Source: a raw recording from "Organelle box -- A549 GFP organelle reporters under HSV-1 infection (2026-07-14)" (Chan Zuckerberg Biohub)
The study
Live A549 human lung adenocarcinoma cells, each well carrying one GFP-tagged organelle marker, are left uninfected or given mCherry-tagged herpes simplex virus 1 (HSV-1) at MOI 3 and imaged on a spinning-disk confocal. With this marker there are 32 infected fields (wells C5, D5) and 18 uninfected fields (A5, B5).

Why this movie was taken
It is one field of a systematic collection pairing organelle reporters with infection, not chosen for what it shows; it may be uneventful. This well received virus. Four panels show the same field. Top left: GFP-tagged PNPLA2, a marker for lipid droplets, as a maximum projection that may not span the cells' whole depth. Top right: label-free phase, one plane. Bottom left: the virus's mCherry, which reports infected cells, one plane. Bottom right: Hoechst (DNA), one plane, so nuclei at other depths may look dim or blurred. Six frames, at 0, 3, 6, 9, 12 and 15 h after virus addition; 0.351 µm per pixel. Cells can move, divide or detach unseen between frames. Fluorescence is shown with gamma 0.7 and fixed contrast; bright parts can saturate. Bleaching, drift and focus are uncorrected.

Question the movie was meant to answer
Do the PNPLA2 signal, cell shape, nuclei and viral mCherry change over 15 h after virus addition, and if so when and in which cells?

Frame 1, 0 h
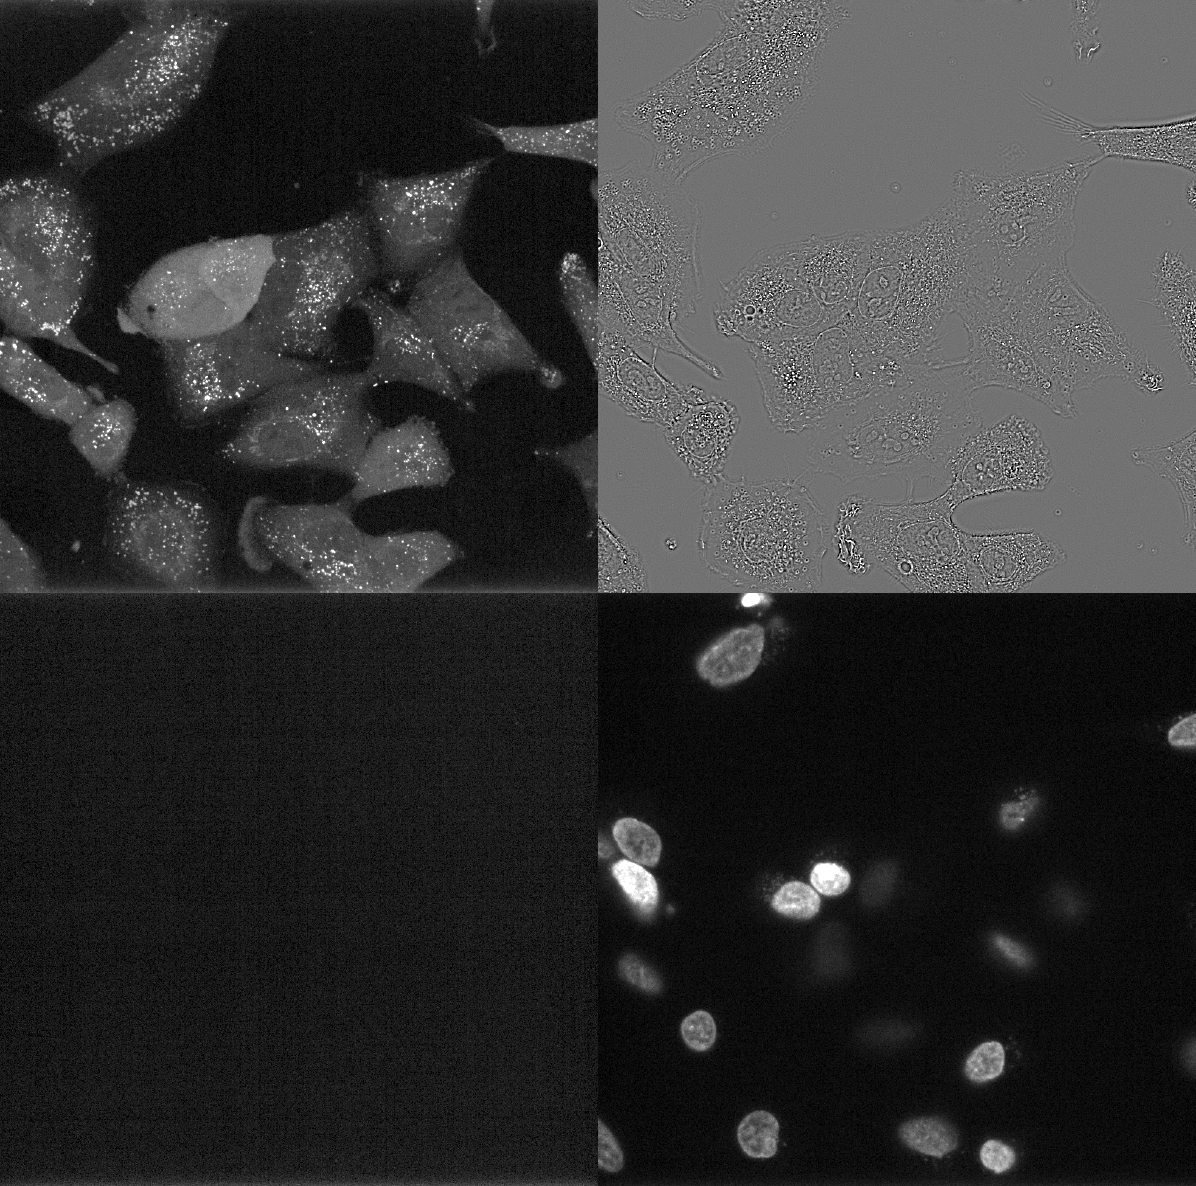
These A549 cells store neutral lipid, mostly triglyceride and cholesterol ester, in droplets that bud from the ER. PNPLA2 (also called ATGL) sits on the droplet surface and takes the first step in breaking triglyceride down, releasing fatty acids for membranes, signalling or mitochondrial oxidation. The GFP tag therefore shows where the lipase is, not how much lipid is stored or how active the enzyme is.

At the start, PNPLA2 marks many separate puncta, often clustered on one side of the nucleus, over a diffuse pool that is probably cytosolic or ER-associated. Expression varies: one strongly diffuse area encloses two adjacent nuclei, either a binucleate cell or two closely apposed, perhaps sister, cells. The cells are spread and attached, some with thin trailing processes, and phase shows granular cytoplasm and nucleoli. In-focus nuclei are mostly smooth ovals with textured chromatin.

HSV-1 is known to deliver its genome to the nucleus, replicate there and take over host transcription and membranes. No mCherry rises above background, as expected before viral genes are expressed; this cannot tell which cells have taken up virus. At MOI 3, random (Poisson) delivery would reach about 95% of cells, though timing could differ. The test is whether lipase distribution, cell shape and nuclei change as mCherry appears.

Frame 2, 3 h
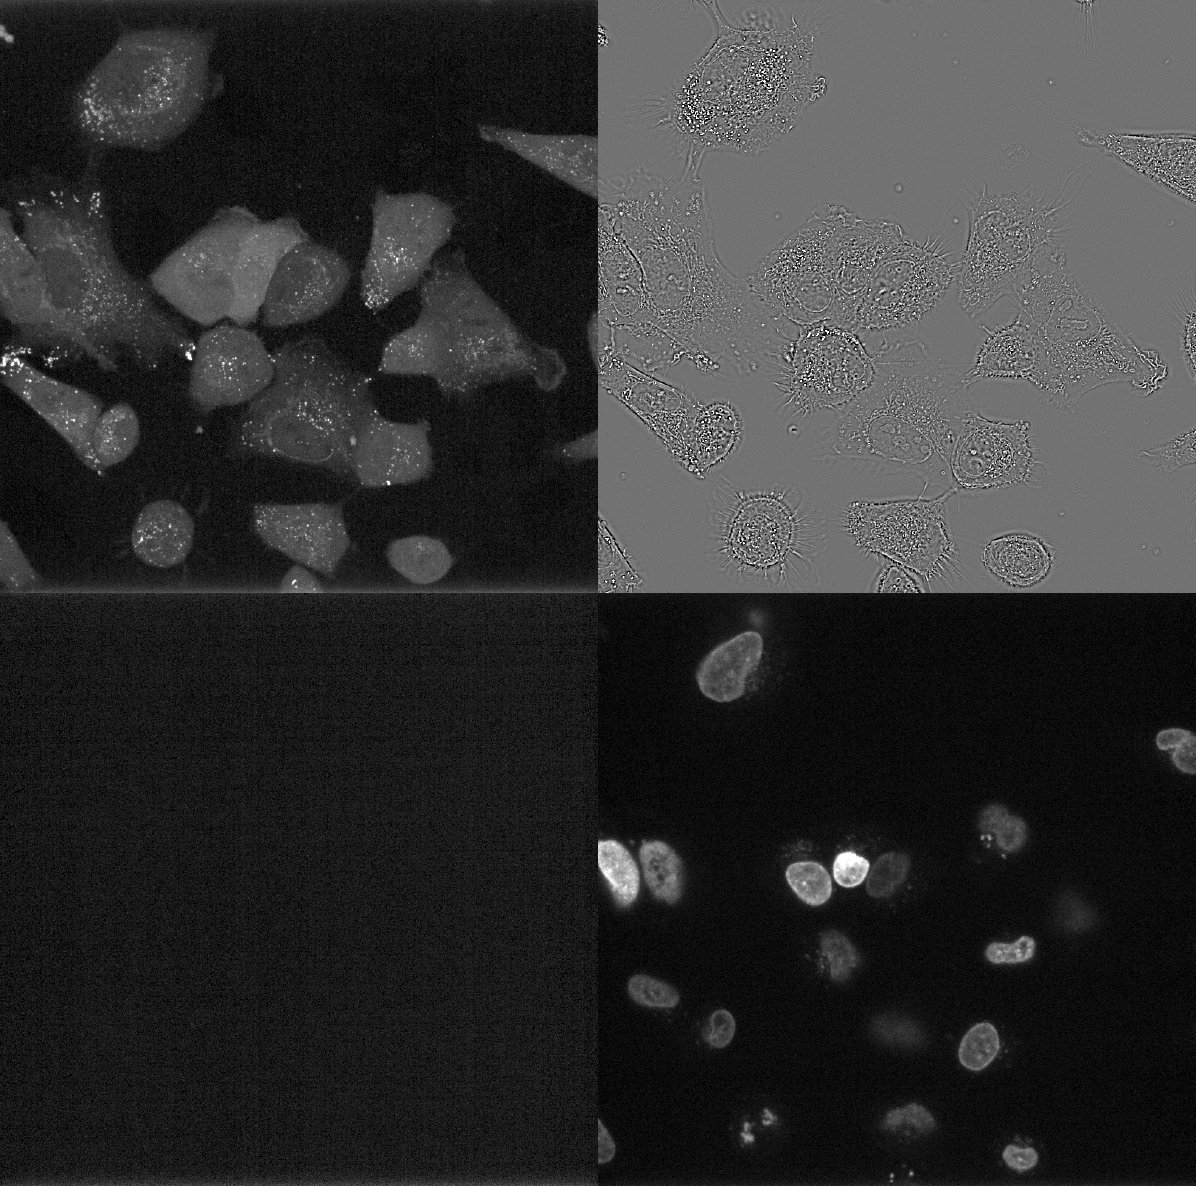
Many cells are pulling in their margins before viral mCherry is detectable. One formerly flat cell is now nearly round and ringed by retraction fibres, its membrane still tethered at old adhesion sites, and several neighbours are more compact, though others remain spread; the area the cells cover falls by about 18%. This suggests altered adhesion or actomyosin tension. Uninfected fields instead spread further over these 3 h, by 4 and 13% in two of them, so ordinary culture does not explain the contraction. Early HSV-1 activity is a likely cause, since reporter signal can lag entry and viral gene expression, but handling during virus addition is not excluded, and three other infected fields contracted by only 1 to 11%.

PNPLA2 puncta are generally fewer and dimmer while its diffuse pool persists. Bright puncta also thin out in the uninfected fields, so this need not be viral; lipase leaving droplets, shrinking droplets, bleaching or focus could each contribute. Bright puncta remain at some retracting edges.

Some nuclei are indented, possibly squeezed as cells contract. The rounded cell shows only scattered Hoechst-bright bodies, but phase still shows a nucleus-like outline inside it, so its nucleus has probably lifted out of plane rather than fragmented. The strongly diffuse pair now has a clearer boundary, favouring two apposed cells over one binucleate cell.

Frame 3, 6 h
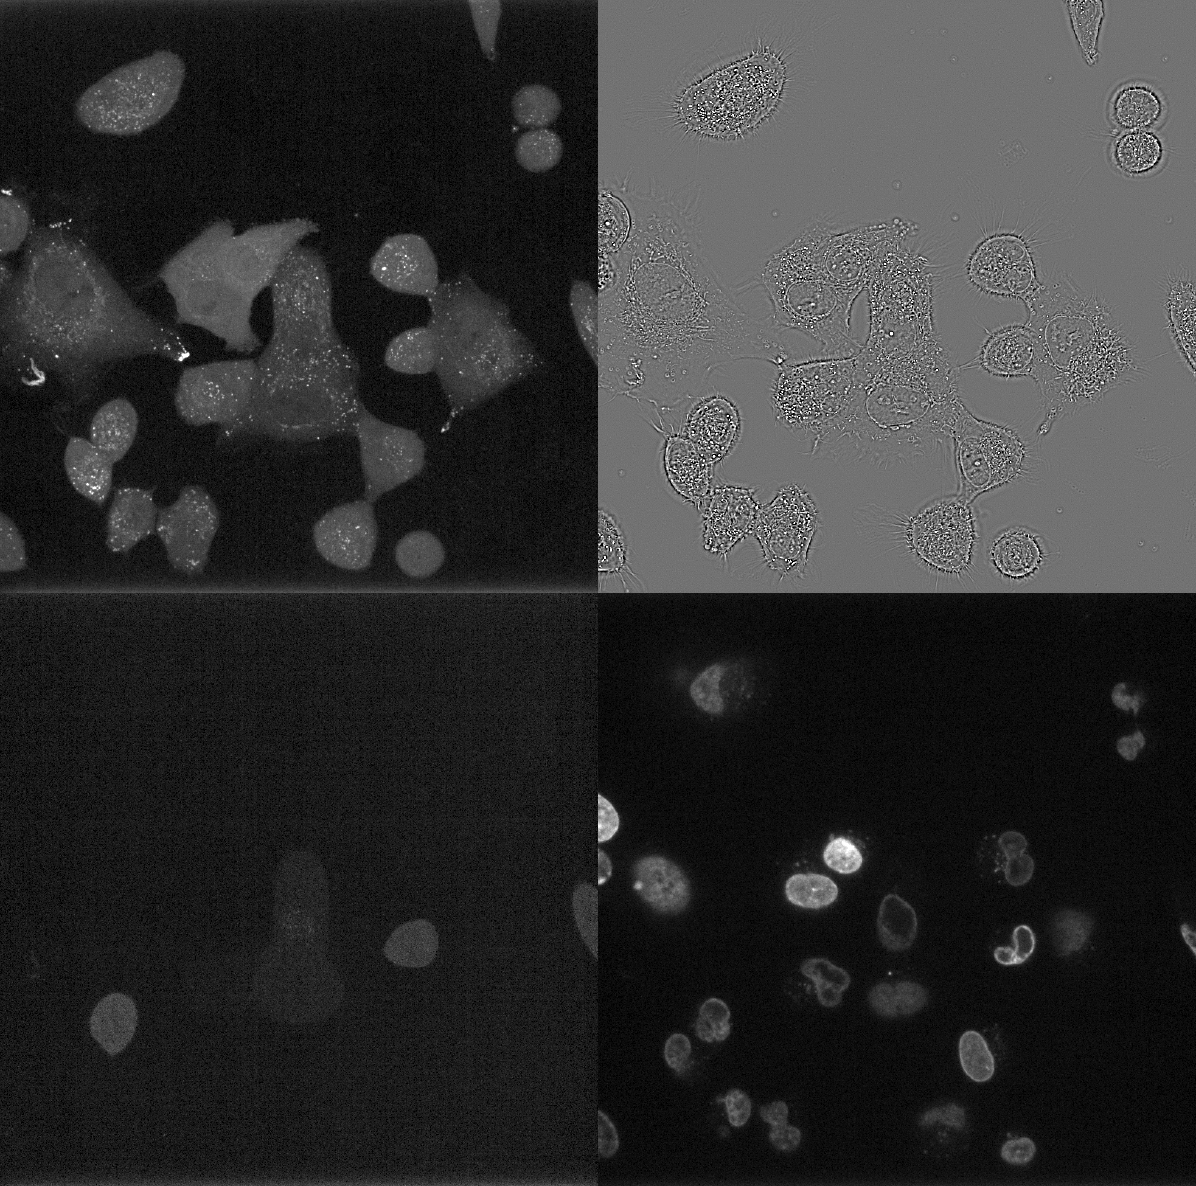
Viral gene expression is now detectable in a minority of cells: mCherry fills two compact cells and one at the field edge. A fainter signal runs at the same level through an elongated cell and the spread cell it now meets, so these two may already share cytoplasm, although overlap is possible. This staggered onset suggests that infection is progressing at different rates.

In one strongly mCherry-positive cell and the elongated cell, Hoechst signal has moved to the nuclear rim around a dim interior. Enlarging HSV-1 replication compartments push host chromatin outward, from about 4 h in Vero cells (PMC6832731), and that is probably the case here. The spread cell's nucleus stays filled. Several mCherry-negative nuclei are also rim-bright or lobed, so they may be infected with the reporter lagging.

The large upper cell has drawn into an oval without mCherry, so contraction does not depend on visible reporter. PNPLA2 puncta look smaller and more scattered in many cells, yet persist in mCherry-positive ones: there is no clear infection-specific loss.

Some cells may have divided unseen. Where a single wedge-shaped cell lay at 3 h, two equal, round cells about 17 µm across now touch, each with a compact nucleus, as newly separated sisters would. Two linked cells also straddle the site of the rounded, fibre-ringed cell, but a cell from the field edge could have moved in beside it, so division is less certain there.

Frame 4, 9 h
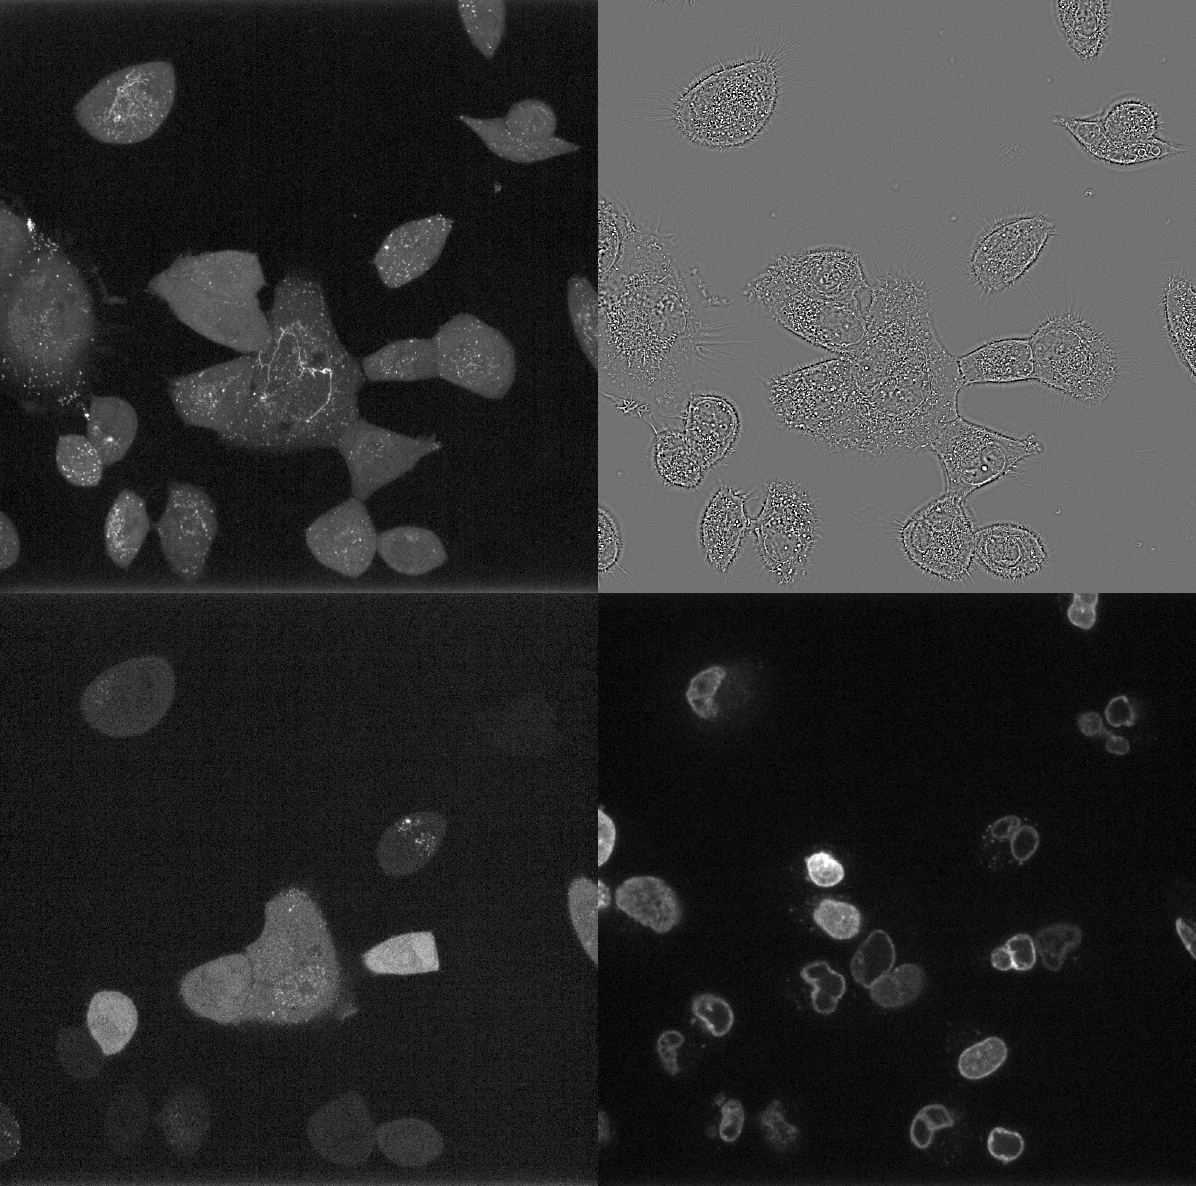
Infection is spreading through gene expression in most of the field: mCherry has risen in the cells positive at 6 h and now appears in many others, still at very different levels. Several rim-bright nuclei lacked mCherry at 6 h but now sit in positive cells, supporting a reporter lag. A neighbour of the brightest cell has just contracted and gained a lobed, rim-bright nucleus, yet remains negative. Conversely, the strongly diffuse pair, the large spread cell and a triangular cell are negative and keep filled nuclei.

The elongated and spread cells now look like one cell: mCherry spans both, no boundary remains between them, and their nuclei touch. They were clearly separate at 3 h, with nuclei about 55 µm apart, closing to 26 µm at 6 h and 13 µm now, so this is not a cell that was binucleate already. Virus-driven fusion is the best reading; the HSV-1 glycoproteins gB, gD and gH/gL suffice to fuse cells (PMC10892784). The elongated cell's nucleus is rim-bright, the spread cell's still filled.

PNPLA2 now traces long, branching threads in this cell and the upper oval cell, both mCherry-positive. These may be ER-related tubules or droplets aligned along microtubules. The cells with brightest mCherry lack them, so threads do not simply track reporter level. One cell has juxtanuclear mCherry puncta, possibly assembly sites or endolysosomes.

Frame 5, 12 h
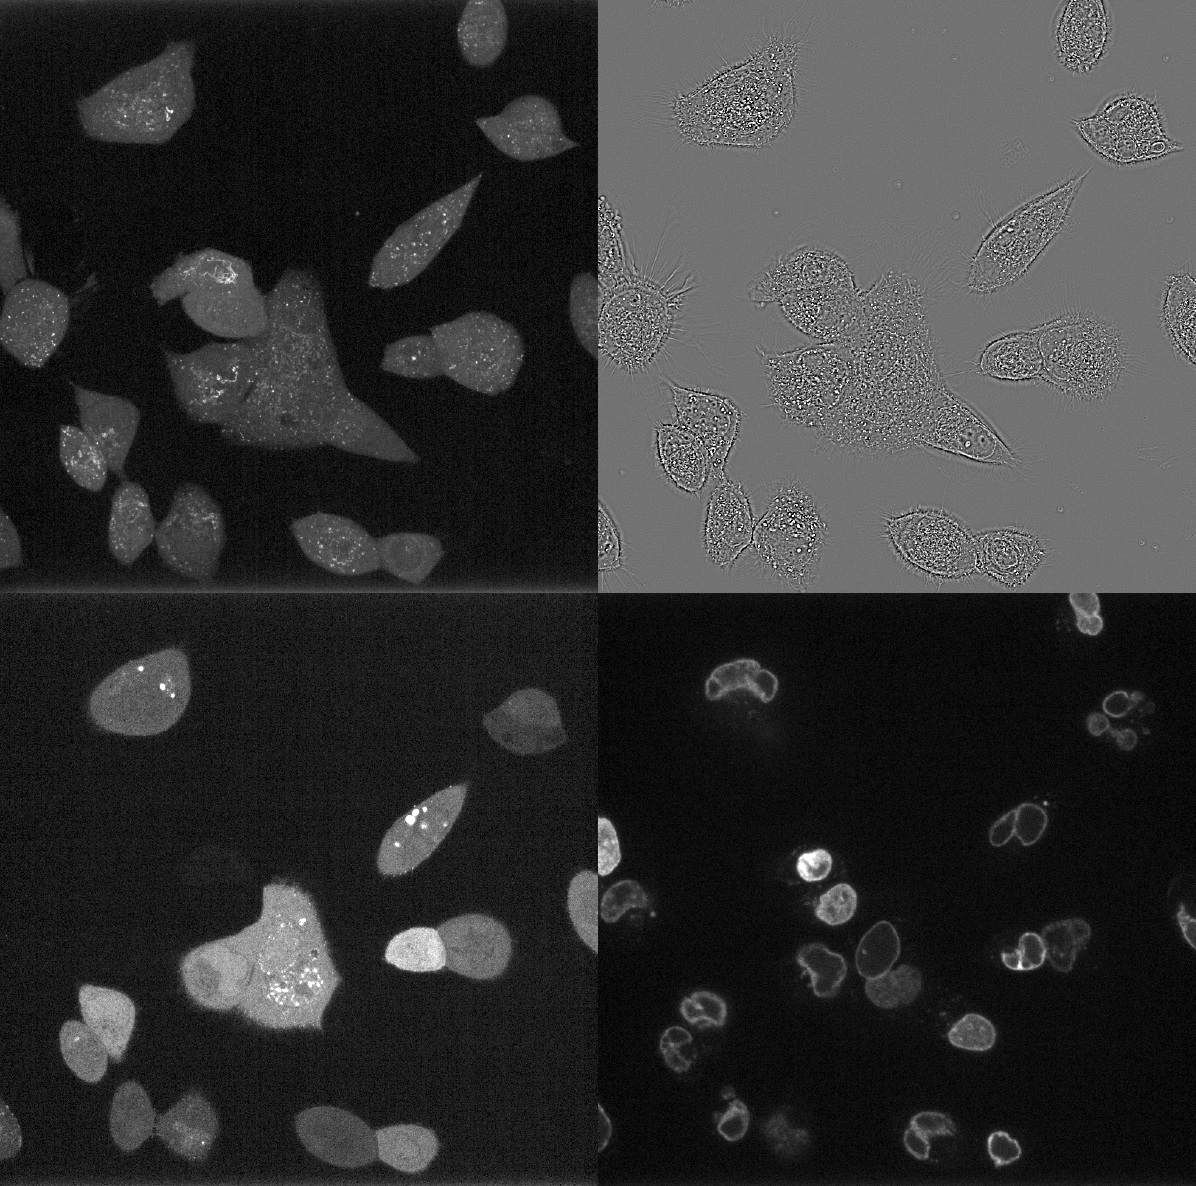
Viral reporter is accumulating and becoming more compartmentalised. mCherry rises in most positive cells, while in the lone elongating cell small puncta give way to fewer, larger bodies. Similar bodies appear in the upper cell, and puncta thicken around the nuclei of the large two-nucleus cell. Assembly sites, endolysosomes or aggregates could explain them; mCherry alone cannot distinguish these.

The contracted neighbour that was negative at 9 h is now clearly positive, strengthening the case for reporter lag. The large spread cell now repeats that sequence, retracting onto fibres with an indented, rim-bright nucleus before mCherry appears. The triangular cell stays negative with a filled nucleus, and its sharp mCherry boundary with the large cell argues against cytoplasmic mixing there.

PNPLA2 threads are moving from cell to cell rather than simply vanishing. Both cells that had them at 9 h now show puncta or short clumps, suggesting the lipase-bearing structures fragmented or redistributed. Meanwhile looped threads have formed in one of the strongly diffuse pair, whose mCherry is only just above background, and coiled clumps lie in the cell beside the large one. Thread formation can therefore begin when reporter is barely detectable. Contraction is not one-way, since the upper and lone cells re-extended points.

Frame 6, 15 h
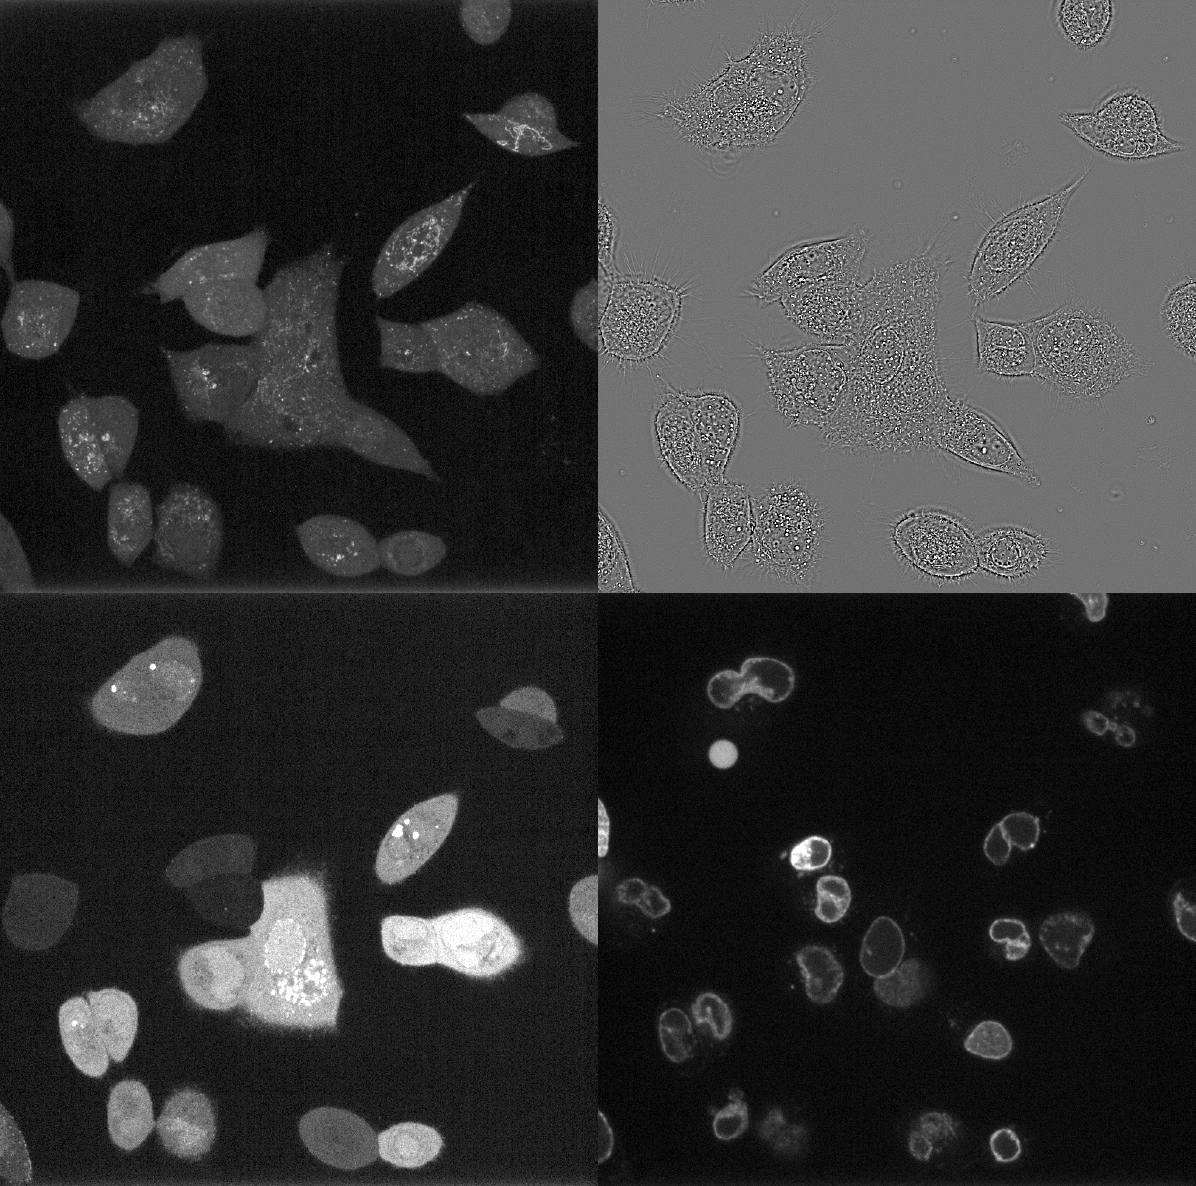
Infection is moving deeper into viral expression while the slowest cells join in. The large spread cell that retracted before reporter appeared is now mCherry-positive, repeating the lag. Both strongly diffuse cells are weakly positive at different levels, with rim-bright, divided nuclei, confirming two cells. The triangular cell stays negative with a filled nucleus, so it is probably uninfected or delayed.

mCherry now stands out inside several nuclei and dots one nuclear rim in the large cell, possibly because a tagged viral protein is accumulating there. The rounder cell beside the brightest one has risen nearly threefold and now exceeds it. Sharing of cytoplasm alone would not do this: the brighter cell did not dim, mixing cannot lift a cell above its donor, and a boundary remains in phase, so its own synthesis is the likelier source.

PNPLA2 threads now appear in the lone cell, which had only puncta before, and in the dimmer member of the upper pair, while those in the strongly diffuse cell have broken up. They form and dissolve in different cells at different times, suggesting reversible remodelling. Most cells remain attached with PNPLA2 puncta, so contraction and nuclear remodelling track infection better than any loss of lipase.

